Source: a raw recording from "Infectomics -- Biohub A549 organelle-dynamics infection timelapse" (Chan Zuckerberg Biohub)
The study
The archive images live A549 human lung adenocarcinoma cells carrying fluorescent reporters, in 3D over time, on a label-free and light-sheet microscope (Mantis), uninfected or infected with Zika or Dengue virus. With this marker there are 30 Zika fields (five wells) and 6 uninfected fields (one well).

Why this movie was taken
It is one field of that systematic collection, not chosen for what it shows, and may be uneventful. Treatment: Zika virus, MOI 5. Left panel, fluorescence: green is G3BP1, cytosolic and able to gather in stress granules; magenta is pAL17, a viral infection reporter. From general knowledge, not the record, such sensors are anchored in the endoplasmic reticulum and move into the nucleus once cut by the viral protease. Right panel: label-free phase of the same field, one plane. 55 frames, 30 min apart, 3 to 30 h after infection (taking the archive's 'hours post perturbation' as the first frame); 0.227 µm per pixel. Fluorescence is a projection that may not span the cells' whole depth, shown with gamma 0.7 and fixed contrast; bright parts can saturate. Bleaching, drift and focus are uncorrected. Fields of one well may overlap.

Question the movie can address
Do the distribution of G3BP1, the infection reporter and the cells' shape change over this period, and if so when and in which cells?

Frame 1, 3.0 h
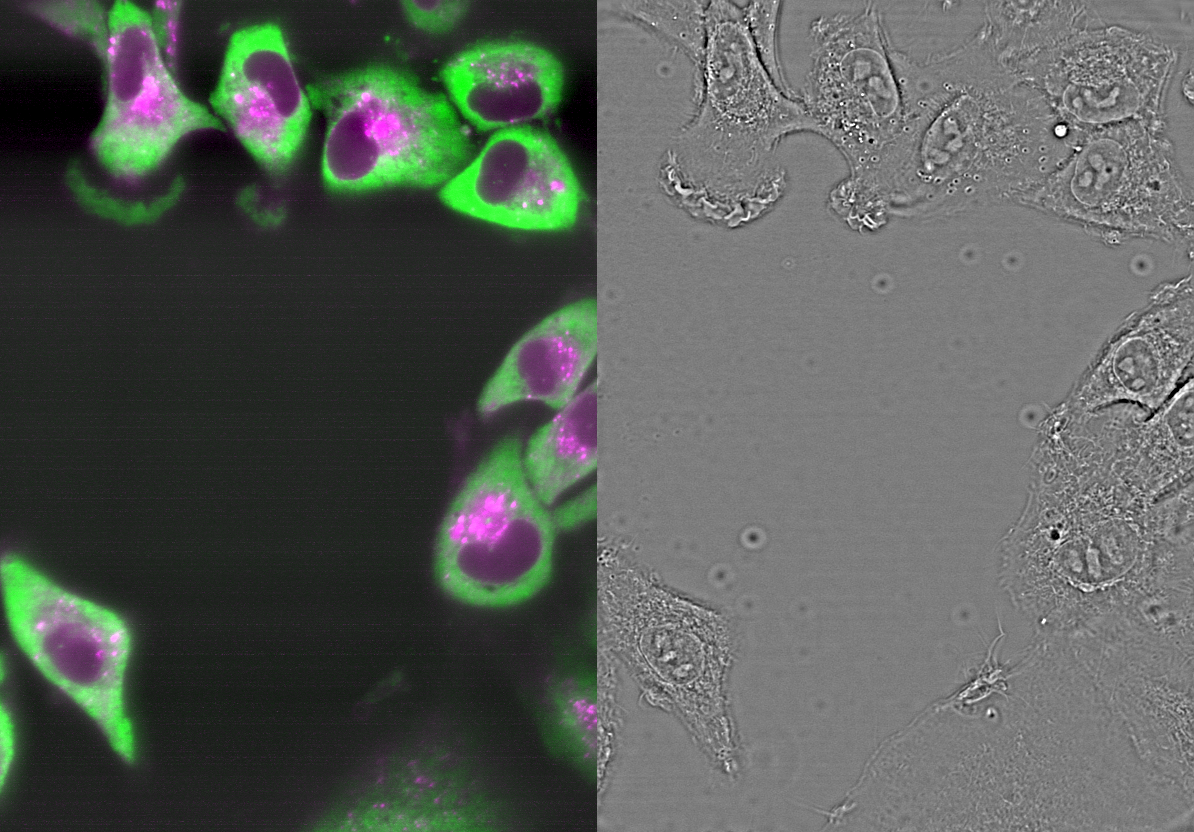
These A549 lung epithelial cells carry two readouts of a Zika infection. G3BP1 is an RNA-binding protein that normally stays dispersed in the cytosol. When translation initiation stalls, for instance after PKR senses double-stranded RNA, it condenses with untranslated mRNA into stress granules. Work elsewhere shows flaviviruses often suppress this response. pAL17 should report the viral protease NS2B-NS3: the virus translates its RNA at the ER, and the protease made there would cut the sensor free to enter the nucleus. The experiment asks which of these changes comes first, and in which cells.

At 3 h the cells look unstressed. G3BP1 fills the cytosol smoothly, without granules, and is excluded from nuclei. pAL17 is concentrated in clumps and puncta beside the nucleus, more compact than a spread ER network, so some probably sits in Golgi or lysosomal compartments. Nuclei already hold a faint, even pAL17 signal, the baseline against which later entry must be judged. Incoming genomes are probably only beginning translation, so little protease is expected, and nothing here shows which cells are infected.

The cells are spread, with intact nuclei and distinct nucleoli. Those bordering the open space push out ruffled lamellipodia, thin enough that G3BP1 is dim there, so they appear motile.

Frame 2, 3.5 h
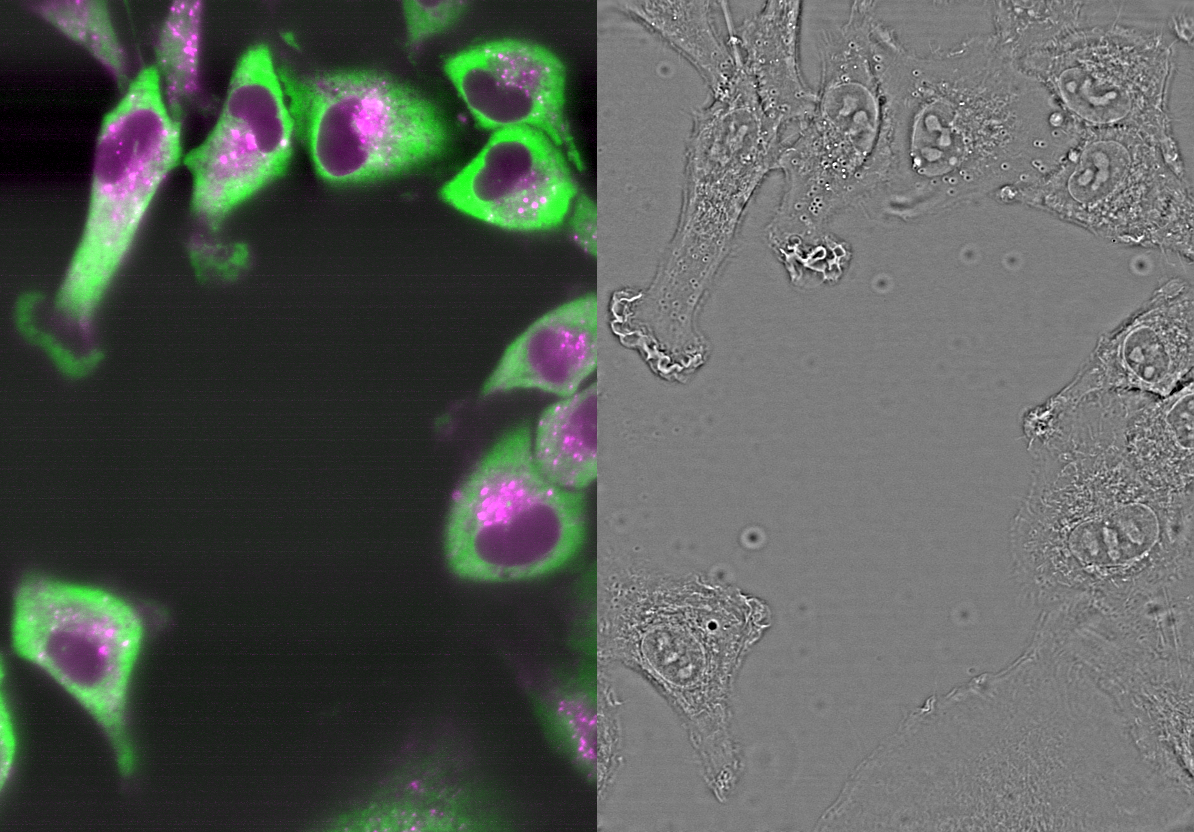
The main activity is migration. The cell at the upper left has driven its ruffled front far into the open space, roughly 35 µm in half an hour, and its nucleus has followed by about half that distance, leaving the body drawn out into a long column. Arp2/3-driven actin polymerization probably pushes the front while actomyosin contraction hauls the nucleus and organelles behind it. The neighbouring cell keeps a smaller, strongly folded ruffle. The isolated cell at the lower left has broadened from a spindle and raised a new ruffle on its side, so it is probably repolarizing.

G3BP1 is dim in the flat zone behind the ruffle but reappears in the ruffle itself, where folds stack up more cytosol, so this pattern reflects thickness and not condensation.

Elsewhere G3BP1 stays smooth and pAL17 remains in perinuclear clumps without clear nuclear gain. The cells are still energetic, with no visible stress response or protease activity; the movement itself need not be virus-related.

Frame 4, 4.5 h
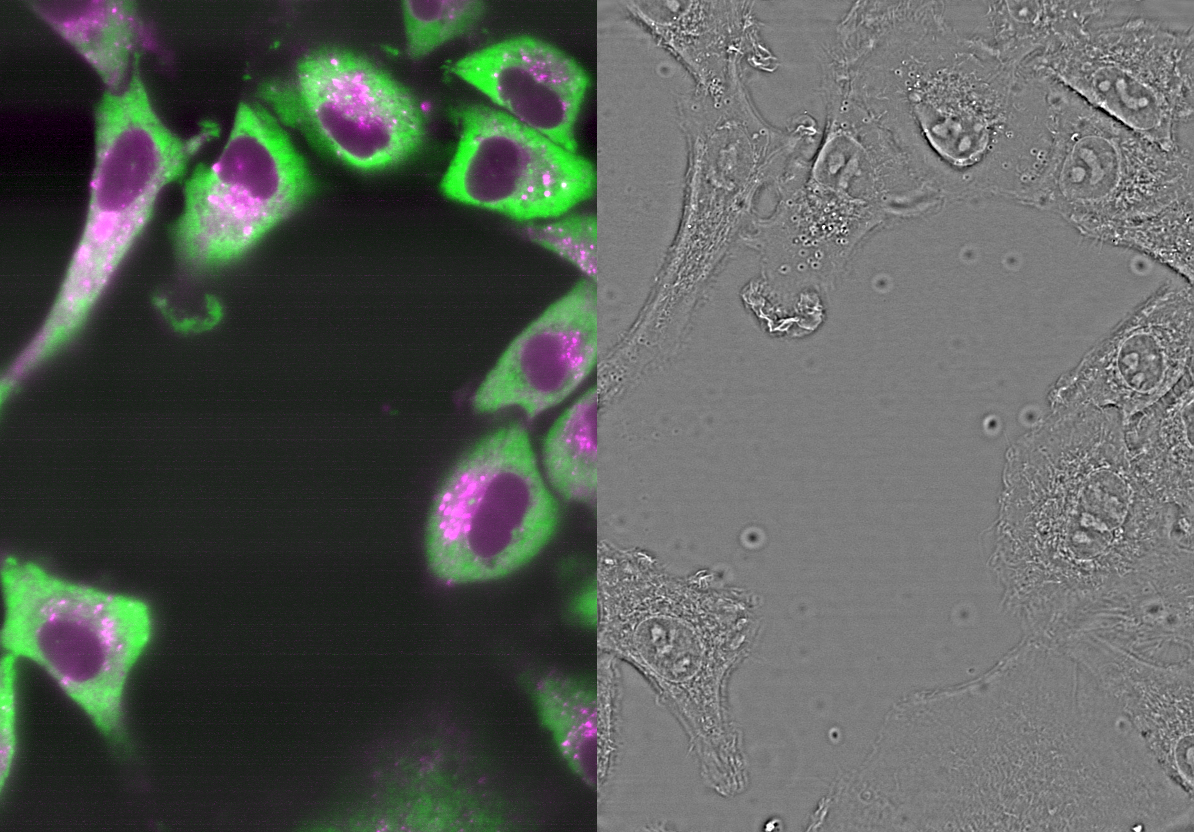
The cells bordering the gap are cycling between protrusion and retraction. The second cell's ruffle collapses into a compact, G3BP1-bright knob by 4.0 h, then reopens as a broad curved ruffle by 4.5 h. G3BP1 dims again in the thin sheet behind it, supporting the thickness explanation: the knob is folded cytosol, not a stress granule. Such cycling probably reflects actin assembly outpacing, then losing to, contraction while adhesions are weak.

The upper-left cell narrows its front and sends a long process out of view, with pAL17 signal spreading along it, while its nucleus barely moves. Above it, a neighbour's process thins to a taut strand, then disappears, probably retracting after losing adhesion.

In the large cell on the opposite side of the gap, pAL17-bearing organelles shift around the nucleus to face the open space as its lamella widens, suggesting polarization.

G3BP1 remains smooth, and no nucleus clearly gains pAL17.

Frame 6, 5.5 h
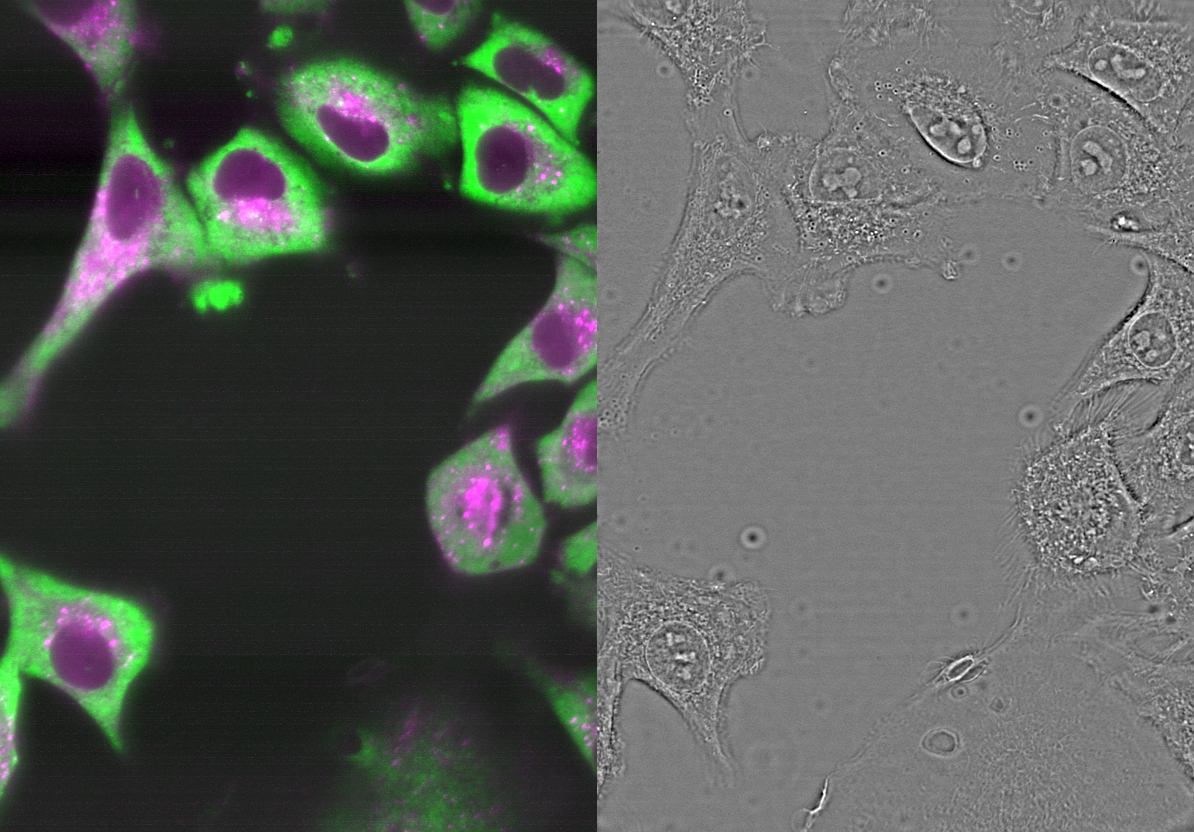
The large cell facing the gap has entered mitosis. At 5.0 h its nucleus was still enclosed but indented, with pAL17-bearing membrane pressing into the dent, probably where dynein and centrosomal microtubules pull on the envelope. By 5.5 h the nuclear outline and nucleoli are gone, G3BP1 reaches the former nuclear area, and pAL17 gathers centrally, so the envelope has broken down. The cell has withdrawn its lamella, leaving retraction fibres as it begins to round up. The organelle shift I read as migratory polarization may instead have been mitotic preparation. Its central pAL17 cannot count as protease-driven nuclear entry while no nucleus exists.

The upper-left cell widens sideways until its flank meets the second cell. The second cell's ruffle switches to its opposite side at 5.0 h; by 5.5 h a bright G3BP1 knob caps a lamella near their contact, whose owner is unclear. It coincides with a ruffled edge, so folded cytosol remains likelier than a granule. Interphase nuclei still show no clear pAL17 gain.

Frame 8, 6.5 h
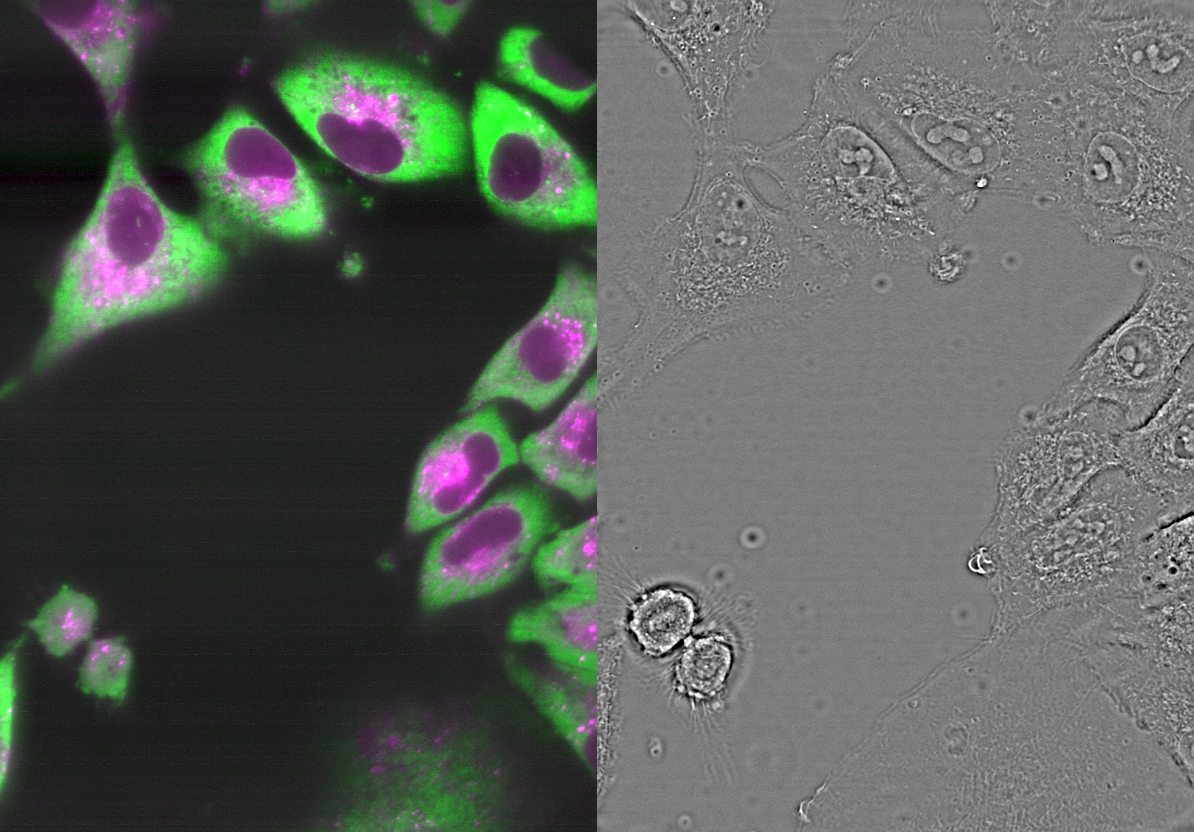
Two cells have completed division, so the cell cycle is still running here at 6.5 h. The mitotic cell facing the gap had split by 6.0 h, its upper daughter already holding small G3BP1-poor lobes around a bright pAL17 clump. By 6.5 h both daughters have flattened against the substrate and rebuilt nuclei that exclude G3BP1. The upper nucleus is lobed around its pAL17 membranes, probably because the new envelope has not yet rounded out.

The lower-left cell lost its nuclear outline and nucleoli by 6.0 h while still spread, then rounded and divided within the next half hour. Its two daughters touch, tethered by retraction fibres. Their weak G3BP1 may simply reflect tall cells lying partly outside the projection.

The upper-left cell broadens its body; the bright G3BP1 crescent along a ruffle ahead of it at 6.0 h is gone by 6.5 h, again fitting folded cytosol. I see no stress granules or clear pAL17 gain in interphase or re-formed nuclei.

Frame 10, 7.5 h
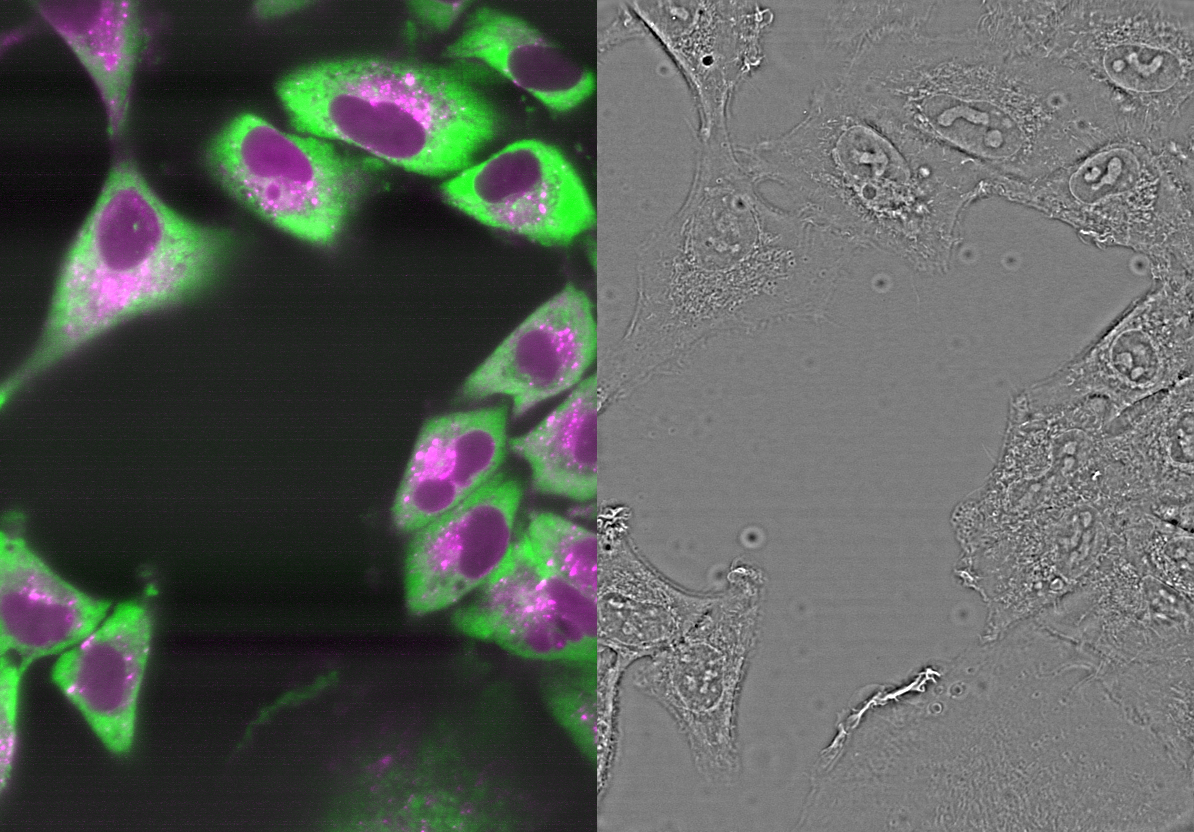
The second cell gives the first sign of viral protease activity. Its nuclear pAL17 climbs from 7.0 h and by 7.5 h exceeds the perinuclear cytosol, which starts to fade, as expected if cut sensor leaves the membranes for the nucleus. Beside this nucleus a round body excludes G3BP1, perhaps a vacuole or a micronucleus. Other nuclei show no clear gain.

The lower-left daughters finish leaving mitosis: within half an hour they go from round to flat, with enclosed nuclei that exclude G3BP1, and by 7.5 h they raise new ruffles. Adhesion and actin assembly have evidently resumed. Their cytosolic G3BP1 brightens as they flatten, supporting the idea that its weakness reflected cell geometry rather than protein loss.

The upper daughter of the other division does not round up its nucleus. By 7.5 h it has two lobes, almost separate, around the pAL17 membranes. My guess that its shape was only a brief stage of envelope re-formation looks weaker; a persistent indentation or faulty chromosome segregation is possible.

The large flat cell folds its edge into a long ruffle containing G3BP1, and a bright knob near the upper-left cell vanishes within 30 min, again unlike a stress granule.

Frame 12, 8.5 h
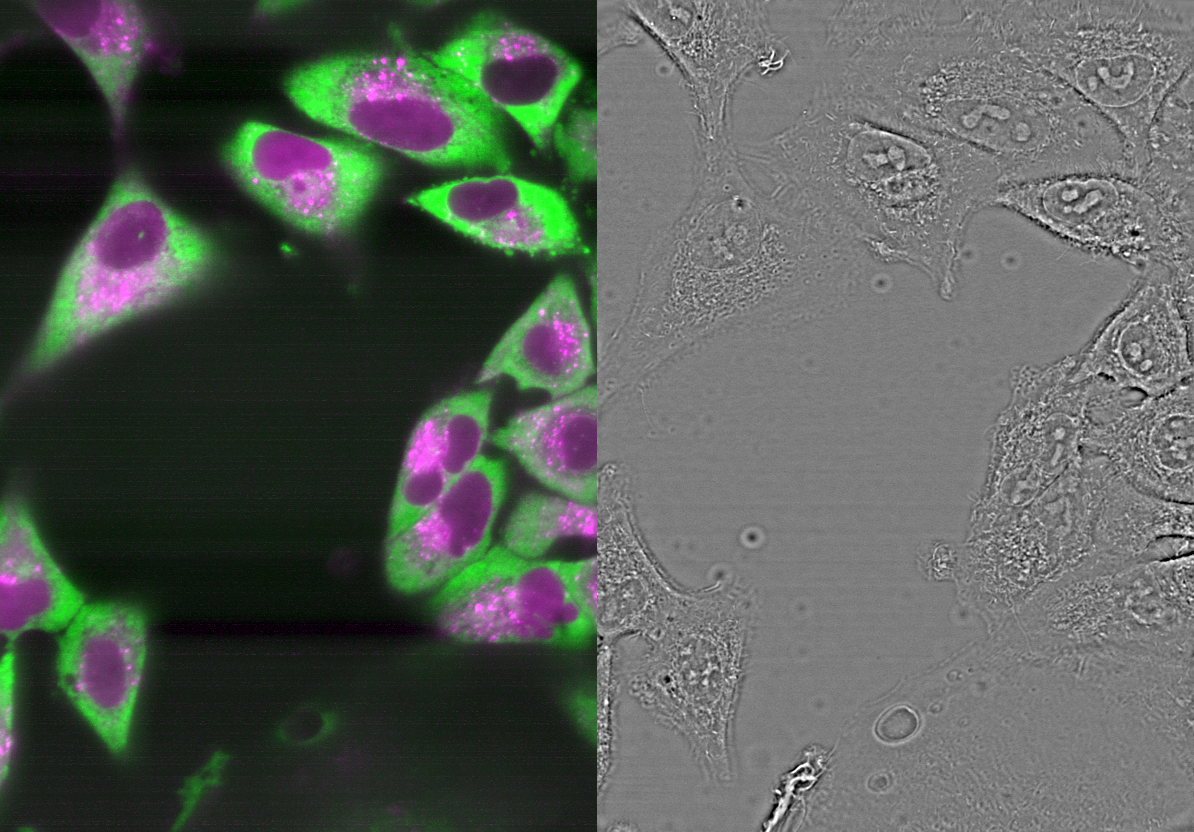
Nuclear pAL17 gain now goes beyond one cell. The second cell's nucleus keeps brightening and clearly exceeds its cytosol at 8.0 and 8.5 h, and its upper neighbour's nucleus has risen by more than half since 6.5 h, to about the cytosolic level. A steady climb with fading perinuclear signal fits progressive protease cleavage. G3BP1 stays smooth in both, so reporter gain comes before any condensation here.

The large flat cell is probably taking up fluid by macropinocytosis. Small round vesicles lie behind its ruffle as the ruffle moves outward and folds up, and by 8.5 h one much larger vacuole sits there, its dark lumen ringed by G3BP1-containing cytosol. Ruffles that close over medium make such vacuoles, and smaller ones can then fuse, though no fusion is visible here.

A cell at the upper right of the gap keeps its shape until 8.0 h, then contracts into a narrow spindle. G3BP1 brightens as its body narrows, and bright beads line its margin. These are probably small blebs or stubs of withdrawn membrane, since they sit on the edge while the inner cytosol stays smooth. Its nucleus and nucleoli remain intact, so this is not yet mitosis.

The divided cell's upper daughter still has two nuclear lobes, now resembling two nuclei.

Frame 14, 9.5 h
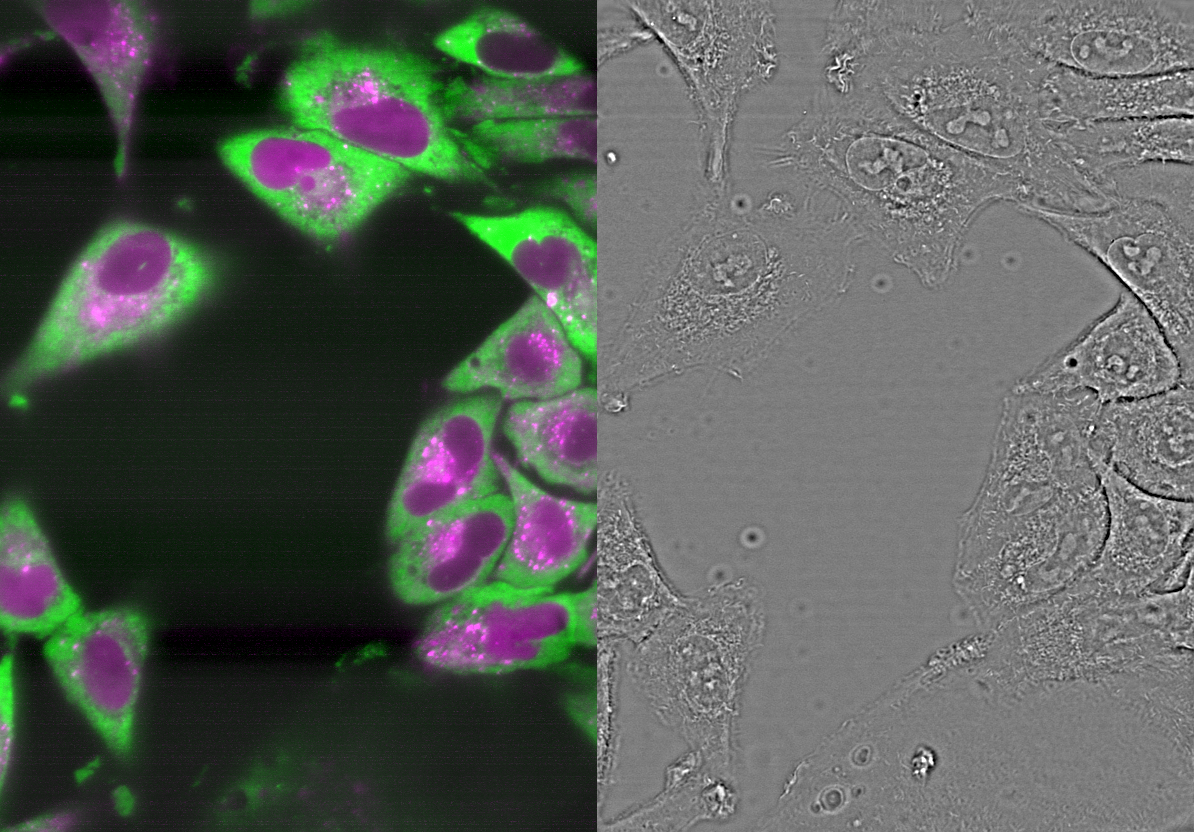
The second cell and its upper neighbour now have nuclei at least twice as pAL17-bright as their cytosol, and a lower-left daughter's nucleus overtakes its own cytosol. The perinuclear pool shrinks as the nuclei fill, which fits protease cleavage and not a general brightening. G3BP1 forms no granules in any of them.

The upper-right cell has reversed its contraction instead of dividing. By 9.0 h its marginal beads are gone, which supports blebs or membrane stubs, and it bends toward the cell below. By 9.5 h it stretches along that neighbour, forming a taut, concave edge with its nucleus notched but intact. New adhesion and actomyosin tension probably shape this edge.

In the large flat cell, the ruffle collapses and the big vacuole shrinks within half an hour, then stays small. This fits a macropinosome losing water and membrane as it matures, though I cannot rule out its emptying outward.

The second cell trades its narrow protrusion for a broader lamella and presses against its upper neighbour. The round body beside its nucleus has an even, nucleus-like pAL17 signal, so a micronucleus now seems likelier than a vacuole. The divided cell's nuclear lobes nearly meet on one side, so one folded nucleus remains possible.

